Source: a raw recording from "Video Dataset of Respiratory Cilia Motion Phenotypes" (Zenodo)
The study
The authors filmed live mouse trachea pieces at different temperatures and under drug and ACE2 manipulations, to build a benchmark collection of 872 videos for developing computer methods that segment ciliated areas and analyse ciliary beating. Tracheas of BALB/c mice (6-10 weeks) were cut into rings, kept in L-15 medium and imaged within 2 days.

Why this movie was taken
It is one of 14 control clips, at room temperature (22 C), with no stimulus recorded during the clip. At least three ciliated edges per sample were filmed, not chosen for a particular event. The airway epithelium's ciliated edge is seen from the side. Grey is label-free transmitted light (DIC), one focal plane; there is no fluorescent marker. The single panel is 640 x 640 pixels, 0.0998 µm per pixel (64 µm wide). There are 125 frames, 8 ms apart, covering 0 to 0.992 s; timing rests on the stated 250 frames/s. Each frame averages two raw frames; column stripes were subtracted and contrast was stretched, without registration. The recording is dim, so camera noise is amplified. Small motionless dark specks are probably dust in the optics, and faint lines or grid camera pattern (both inferred). The larynx direction and number of mice are unknown.

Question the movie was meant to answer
What motion, if any, do the cilia along this untreated edge show within one second, where, and with what timing?

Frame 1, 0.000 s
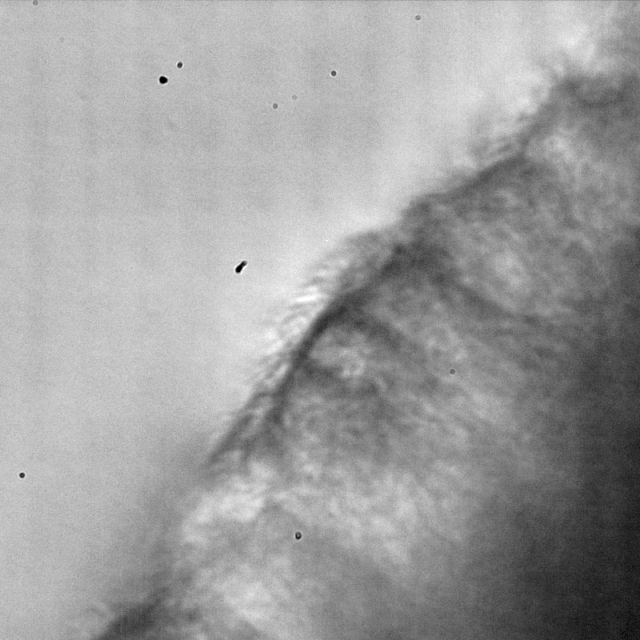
Multiciliated cells of the mouse trachea line this cut edge, each carrying many motile cilia on the apical surface facing the lumen, now filled with medium. In each cilium, known from other work, axonemal dynein motors burn ATP to slide microtubule doublets against one another, and the axoneme's linkages turn that sliding into bending. A fast, fairly straight effective stroke followed by a curved recovery stroke pushes fluid one way, and slight phase lags between neighbours can form metachronal waves. In the animal this carries mucus and trapped particles toward the larynx. The clip probes whether unstimulated cilia at 22 °C still beat, where and how fast; the cool temperature should slow dynein cycling below body-temperature rates.

The epithelium still bears cilia: a fringe of fine, roughly parallel shafts about 4–6 µm long projects from the dark apical border, clearest over the bulging cell surface mid-edge, and leans obliquely rather than standing upright. Fainter tufts continue along the upper edge, while the border below is blurred, so cilia there may be sparse or simply out of focus. The bulge probably is one or a few domed cell apices. One frame cannot separate a lean caught mid-stroke from a resting posture, so beating remains untested.

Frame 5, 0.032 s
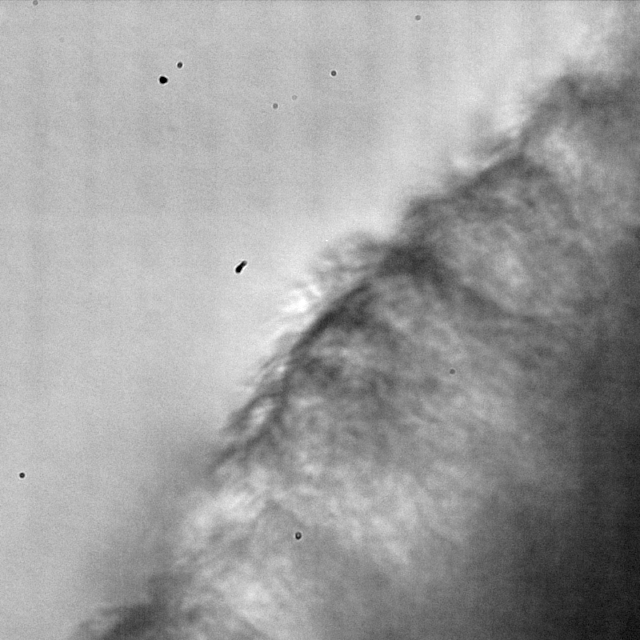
The cilia are beating: within 32 ms the shafts over the bulging apex change angle and grouping, too much and too locally for camera noise or drift of the whole tissue. Those on the bulge's lower flank stay low, their outer shafts about 2.2–2.3 µm from the border, but the flat sheet of 0 ms separates into strands that arch off the surface by 32 ms. At the bulge's upper end the cilia go from a smooth, tall canopy to a looser, splayed tuft. Neighbouring groups thus seem to be at different points in the stroke, though five frames cannot show a travelling wave or separate effective from recovery strokes. The fringe has not returned to its starting posture, so one cycle probably lasts longer than 32 ms, a rate below about 30 Hz.

Tufts farther up the edge and at its lower end also change, so activity extends beyond the bulge. The apical border changes outline only slightly while deeper tissue stays nearly still. Beating cilia may push back on the soft cell apices, although cilia passing in front of the border could contribute.

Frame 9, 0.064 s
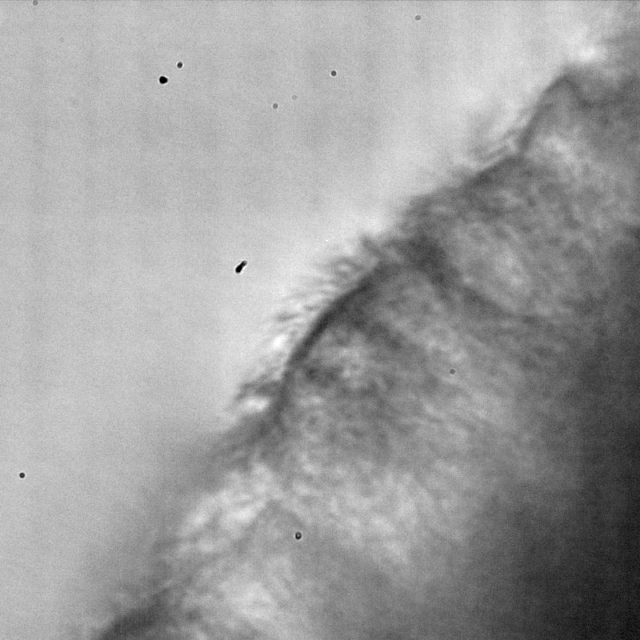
The cilia on the bulge's lower flank now leave their low posture and swing outward, so they move as a group through a stroke rather than simply jittering in place. Lying along the surface until about 40 ms, they lift from about 48 ms and stand out as a distinct tuft by 64 ms, their tips moving toward the bulge's upper end and reaching nearly 4 µm from the border. Over mid-bulge the fringe opens into separate, nearly parallel shafts, while the upper tuft changes from a curled canopy to a more erect comb. This lift is gradual, without a sudden sweep, and may be part of recovery, but its stroke phase is unproven.

The lower-flank cilia have shown one low phase and one lift so far, with no repeat. Their cycle therefore probably lasts longer than 64 ms, a rate below about 16 Hz.

The apical border beneath them moves by no more than roughly 0.1–0.2 µm, which could be slight loading of a soft apex or cilia uncovering the border.

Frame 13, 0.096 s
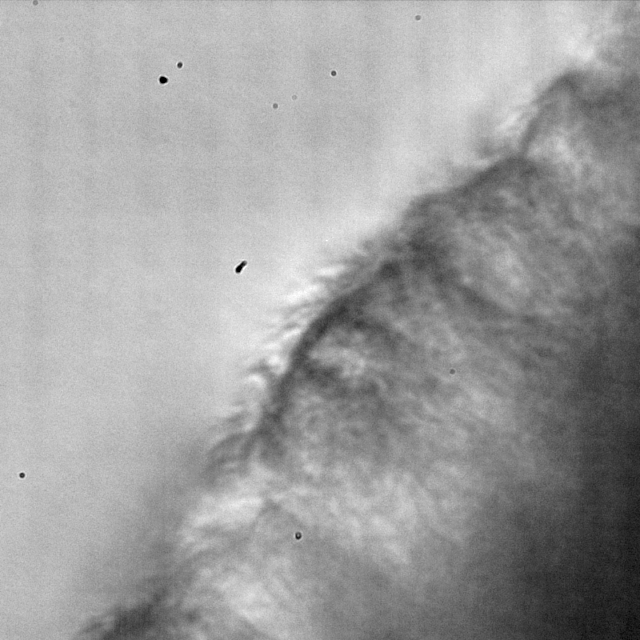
The cilia beat in groups at different stages along the edge. The lower-flank tuft keeps lifting only slowly and has not folded again by 96 ms. Just below it, cilia that lay blurred along the surface rise from about 80 ms and form arched shafts by 96 ms, some 30 ms after their neighbour. This delay could be a phase lag running down the edge, perhaps part of a metachronal wave, or simply two groups with different rates; one pass cannot tell them apart. Meanwhile the mid- and upper-bulge cilia swing the other way, their tips tilting toward the lower end as the erect upper comb settles into a lower fringe.

The slow lift with curved shafts makes recovery more likely, though unproven. The lower-flank cilia lay low from the start of the clip and have not come down again, so their cycle probably exceeds about 96 ms, slower than roughly 10 Hz, which is plausible for dynein at 22 °C.

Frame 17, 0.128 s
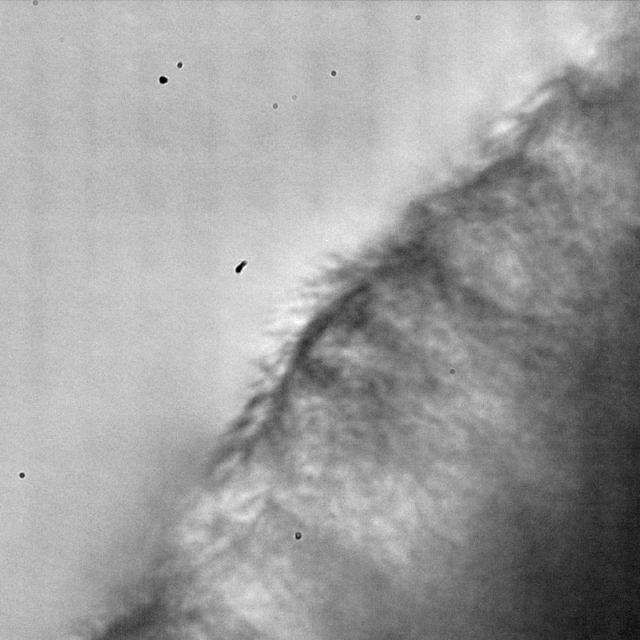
The lower-flank cilia complete their swing and fold down again, giving the first rough beat period. Their tuft loosens at 104 ms, becomes a row of outward-pointing shafts by 112 ms, and bends toward the lower end at 120 ms. By 128 ms it lies as oblique strands close to the apex. That posture closely matches the one at 0–8 ms, so one cycle takes roughly 120–130 ms, or about 8 Hz, plausible for dynein at 22 °C, though a single repeat is thin evidence.

The fold takes about 16–24 ms, against more than 50 ms for the lift. This asymmetry suggests a fast effective stroke toward the lower end and a slow recovery, although out-of-plane motion could distort both.

The arched group below folds almost together with its neighbour, so the 30 ms delay noted earlier does not hold through the stroke. Upper-bulge cilia instead open into a raised comb while the lower ones are down, so phase still differs along the edge. The mid-bulge border begins to thicken and darken, perhaps as cilia there lie across it.

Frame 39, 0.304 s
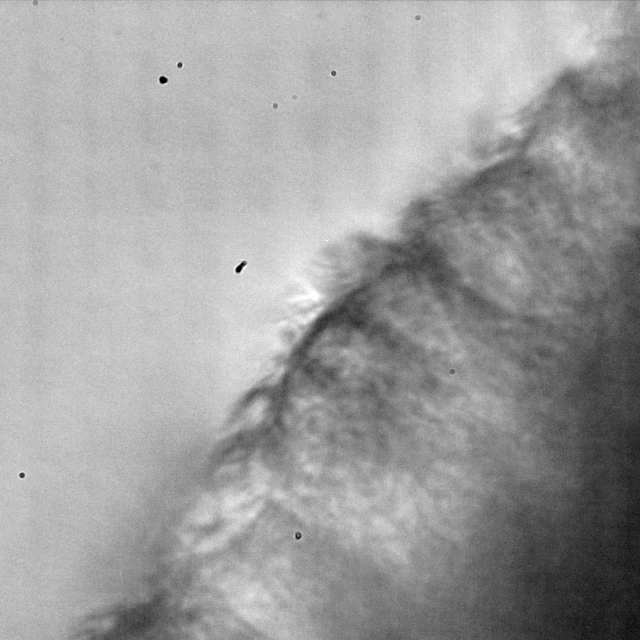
The cilia keep beating, and the lower-flank group repeats its cycle regularly. Its shafts form a hooked arch off the apex at 176 ms and a closely similar arch at 304 ms, so one cycle takes about 130 ms, or 7–8 Hz, in line with the first estimate.

This cycle supports the stroke assignment. The folded cilia rise as a strongly curved loop by 192 ms, which fits recovery, then extend into straighter shafts that sweep toward the lower end between about 224 and 248 ms. The downward sweep is again faster than the return.

Upper- and mid-bulge cilia do not repeat with that group: they lie low at 176 ms but form a tall, curled canopy at 280–304 ms, a posture last seen in the first 24 ms of the clip, about 280 ms earlier. The mid-bulge border, thick and dark from about 120 to 170 ms, thins again by 184 ms. Neighbouring groups thus follow different rhythms, perhaps from cell-to-cell differences in rate with only weak hydrodynamic coupling. The deeper tissue stays essentially in place, so these changes arise at the ciliated surface.

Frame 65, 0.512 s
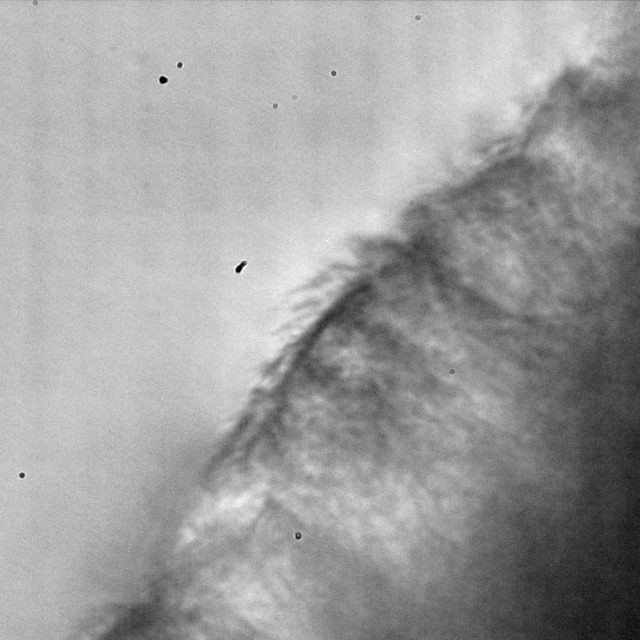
The cilia keep beating steadily, with no sign of stalling or recruitment. The lower-flank cilia lift off the apex near 304 ms and again near 424 ms, and sweep down near 360 ms and again near 496 ms. One cycle thus takes about 120–136 ms, or 7–8 Hz, as before. This regularity suggests dynein still has adequate ATP.

The stroke stays asymmetric: these cilia curl up from the apex over about 50 ms, stand outward until about 488 ms, then sweep toward the lower end within about 16–24 ms. This supports a slow, bent recovery and a faster effective stroke.

Mid-bulge cilia follow a different rhythm. Their tall canopy has gone by about 360 ms, and the border beneath them thickens and darkens from about 410 to 456 ms, then thins abruptly by 472 ms, some 290 ms after it last did so. At 512 ms they stand oblique while the lower flank is already down. Because the two groups keep different periods, this offset is not a fixed lag and cannot be read as a metachronal wave running up the edge. Two overlapping groups of cilia coming into step every few beats could produce the slow pattern, but so could slow-beating cells behind the focal plane.

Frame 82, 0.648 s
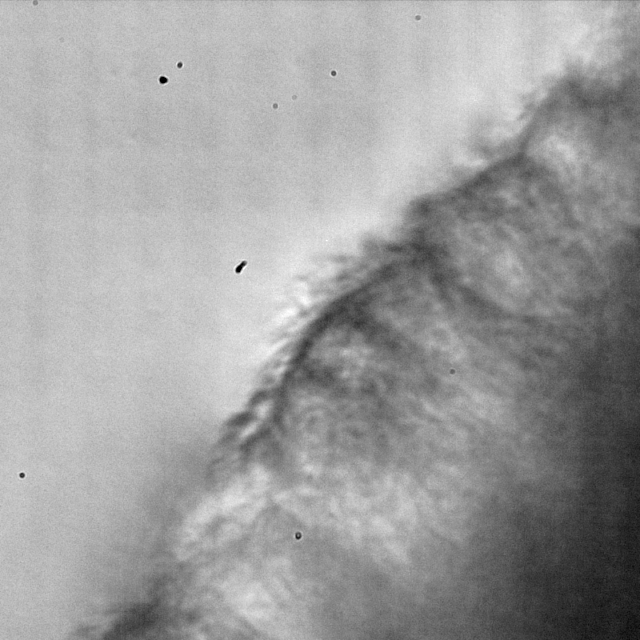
The cilia go through about one further beat without visible weakening, so this edge sustains its rhythm. On the bulge's lower flank, folded cilia form low loops at 536 ms, rise as curved shafts at 560–576 ms and stand farther out near 600 ms. By 624 ms they lie obliquely toward the lower end, and by 648 ms they again form low loops. The loops at 536 and 648 ms fall at different points of the low phase; from one downward sweep, near 496 ms, to the next, near 624 ms, the cycle takes about 128 ms, close to 8 Hz. The curved return and quicker downward sweep again fit recovery and effective strokes.

The upper- and mid-bulge cilia rise into their tall, curled canopy at about 552–592 ms and lower again, about 280 ms after the previous canopy. Their oblique posture at 512 ms does not return at 648 ms, so they do not share the lower flank's period. Different intrinsic rates in neighbouring cells remain the simplest reading, with hydrodynamic coupling too weak to lock them together. Without a common period, there is no stable lag here to call a metachronal wave.

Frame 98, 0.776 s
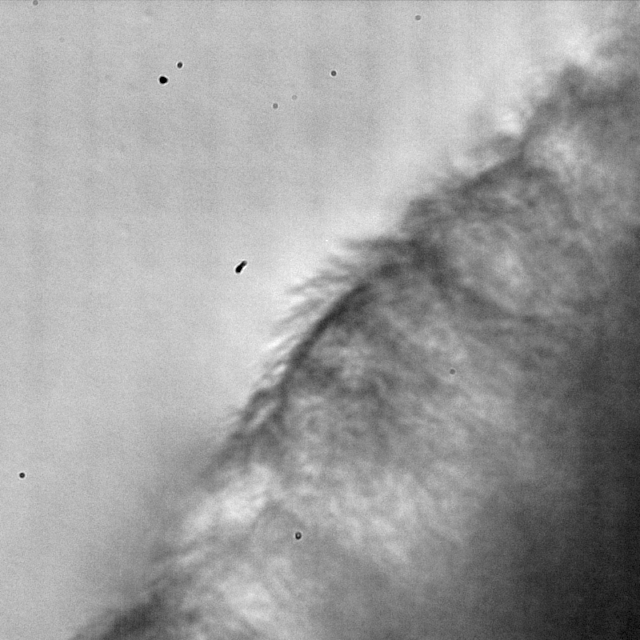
The cilia sustain the beat, with about one more lower-flank cycle and no lasting change in its extent or strength. These cilia form low loops at 648 ms, rise as curved shafts around 688–696 ms, stand outward through about 712–744 ms and lie in similar loops at 776 ms. If these are the same phase, the cycle takes about 120–130 ms, or roughly 8 Hz, within the earlier range; small variation between beats is plausible.

The mid-bulge cilia do not return to the same posture with them: they are loosely splayed at 648 ms but long, straight and oblique toward the lower end at 776 ms, having looked oblique near 688 ms too. Coupling between these groups is probably loose, although out-of-plane bending could alter the apparent phase.

The mid-bulge border thickens and darkens at about 700–744 ms and thins abruptly by 752–760 ms, roughly 280 ms after its last release, while deeper tissue stays nearly still. The border change thus belongs to the slow mid-bulge rhythm rather than to each lower-flank fold. Cilia laid across the border or reversible loading of the apex could cause it.

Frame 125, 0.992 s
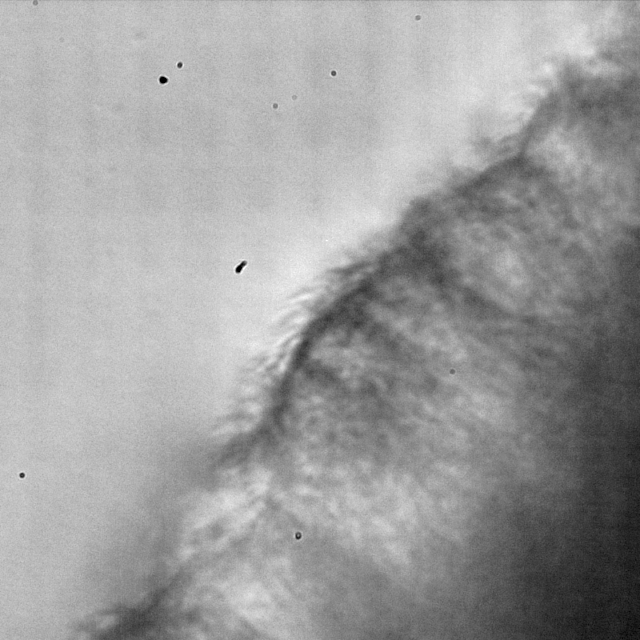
The cilia still beat at the clip's end, so this untreated edge sustains its rhythm for the full second. On the lower flank, a rounded arch at 864 ms sweeps toward the lower end and lies nearly flat by 896 ms. The cilia stay in low loops through 912–928 ms, rise as curved shafts at 944 ms and still stand outward at 992 ms. The postures at 904–912 ms match that at 776 ms, giving about 128–136 ms per cycle, or 7–8 Hz. Individual beats vary by little more than the frame interval, which leaves room for only small natural variation.

Mid- and upper-bulge cilia raise their tall canopy once more at about 816–872 ms, roughly 280 ms after the last one, so this slow pattern has recurred through the clip. Although they look oblique at 912 ms as at 776 ms, their overall posture does not match, so they do not keep step with the lower flank, and a metachronal wave remains unproven.

The mid-bulge border darkens again from about 936 ms, as it does once per slow cycle rather than with every fold. It may be loaded by the cilia, or simply overlapped by them. Transport is unmeasured, since no particle is followed here.

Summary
Multiciliated cells along this edge beat throughout the 0.992 s. Known from other work, axonemal dyneins slide microtubule doublets using ATP, and axonemal linkages turn sliding into bending. Cilia on the bulge's lower flank lay low until about 0.040 s, lifted by 0.064 s, stood out near 0.112 s and folded by 0.128 s. The kymograph shows about seven repeats: folded phases centre near 0.02, 0.15, 0.28, 0.40, 0.53, 0.66, 0.79 and 0.91 s, giving a mean cycle of about 128 ms, steady to within roughly two frames.

Each cycle has a slow lift of roughly 60–70 ms, a quick downward sweep and a low phase of about 40 ms. Curved lifting shafts and faster sweeps suggest recovery and effective strokes respectively, the latter toward the lower end. The next cilia along the bulge do not share this rhythm. Mid- and upper-bulge cilia raise a tall canopy near 0.01, 0.30, 0.58 and 0.85 s, about every 280 ms, with faster movements of about 10–11 Hz in between. Deeper tissue stays nearly still, so the motion arises at the ciliated surface.

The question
The movie answers most of the question. Lower-flank cilia clearly beat at about 7.8 Hz, with cycles of roughly 112–136 ms and no progressive slowing; the kymograph shows this best. Frames at 0.000 and 0.064 s show the change in posture, 0.176 and 0.304 s the hooked arch one cycle apart, and 0.648 and 0.776 s similar folded loops. Cilia at the bulge's lower end move at about 9–10 Hz, and the mid- and upper bulge mixes the slow 3.6 Hz pattern with about 7 and 10–11 Hz; a one-second clip separates rates only to about 1 Hz. More distant cilia also move, mostly near 8–10 Hz but with weak repeats, and out-of-focus stretches cannot be called inactive. These rates are near the resting 9–10 Hz reported for excised mouse trachea [PMC2654158, PMC8008965], though temperatures may differ. Neighbouring groups differ in rate, so no fixed phase lag spans the bulge, and neither a metachronal wave nor its direction is established. Stroke direction is provisional, and fluid transport is unmeasured.

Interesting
1. Lower-flank cilia linger folded for about 40 ms of each cycle. This could be a rest phase, which other work counts as part of the airway ciliary beat [PMC5187524], or slow out-of-plane recovery. The dwell is fairly sure, its meaning uncertain. Tracing single cilia at higher frame rates from side and top, across temperatures, would test whether cooling lengthens this phase selectively.

2. Within about 10 µm along the edge, a regular 7.8 Hz beat gives way to a pattern that repeats only every 280 ms. Two overlapping groups near 7 and 11 Hz could come into step at that interval, or slow-beating cells could lie behind faster ones. The different rhythm is fairly sure, its cause is not. Longer multi-plane recordings of single cells, with altered medium viscosity, would separate intrinsic rates from hydrodynamic coupling.

3. The mid-bulge border thickens and darkens once per slow cycle, near 0.14, 0.45 and 0.72 s and again at the end, while under the lower flank the border shifts only about 0.1 µm with the beat. Cilia could be loading a soft apex, or merely overlapping it. The timing is fairly sure, the mechanics doubtful. A membrane label, with dynein inhibition as a control, would separate deformation from overlap.

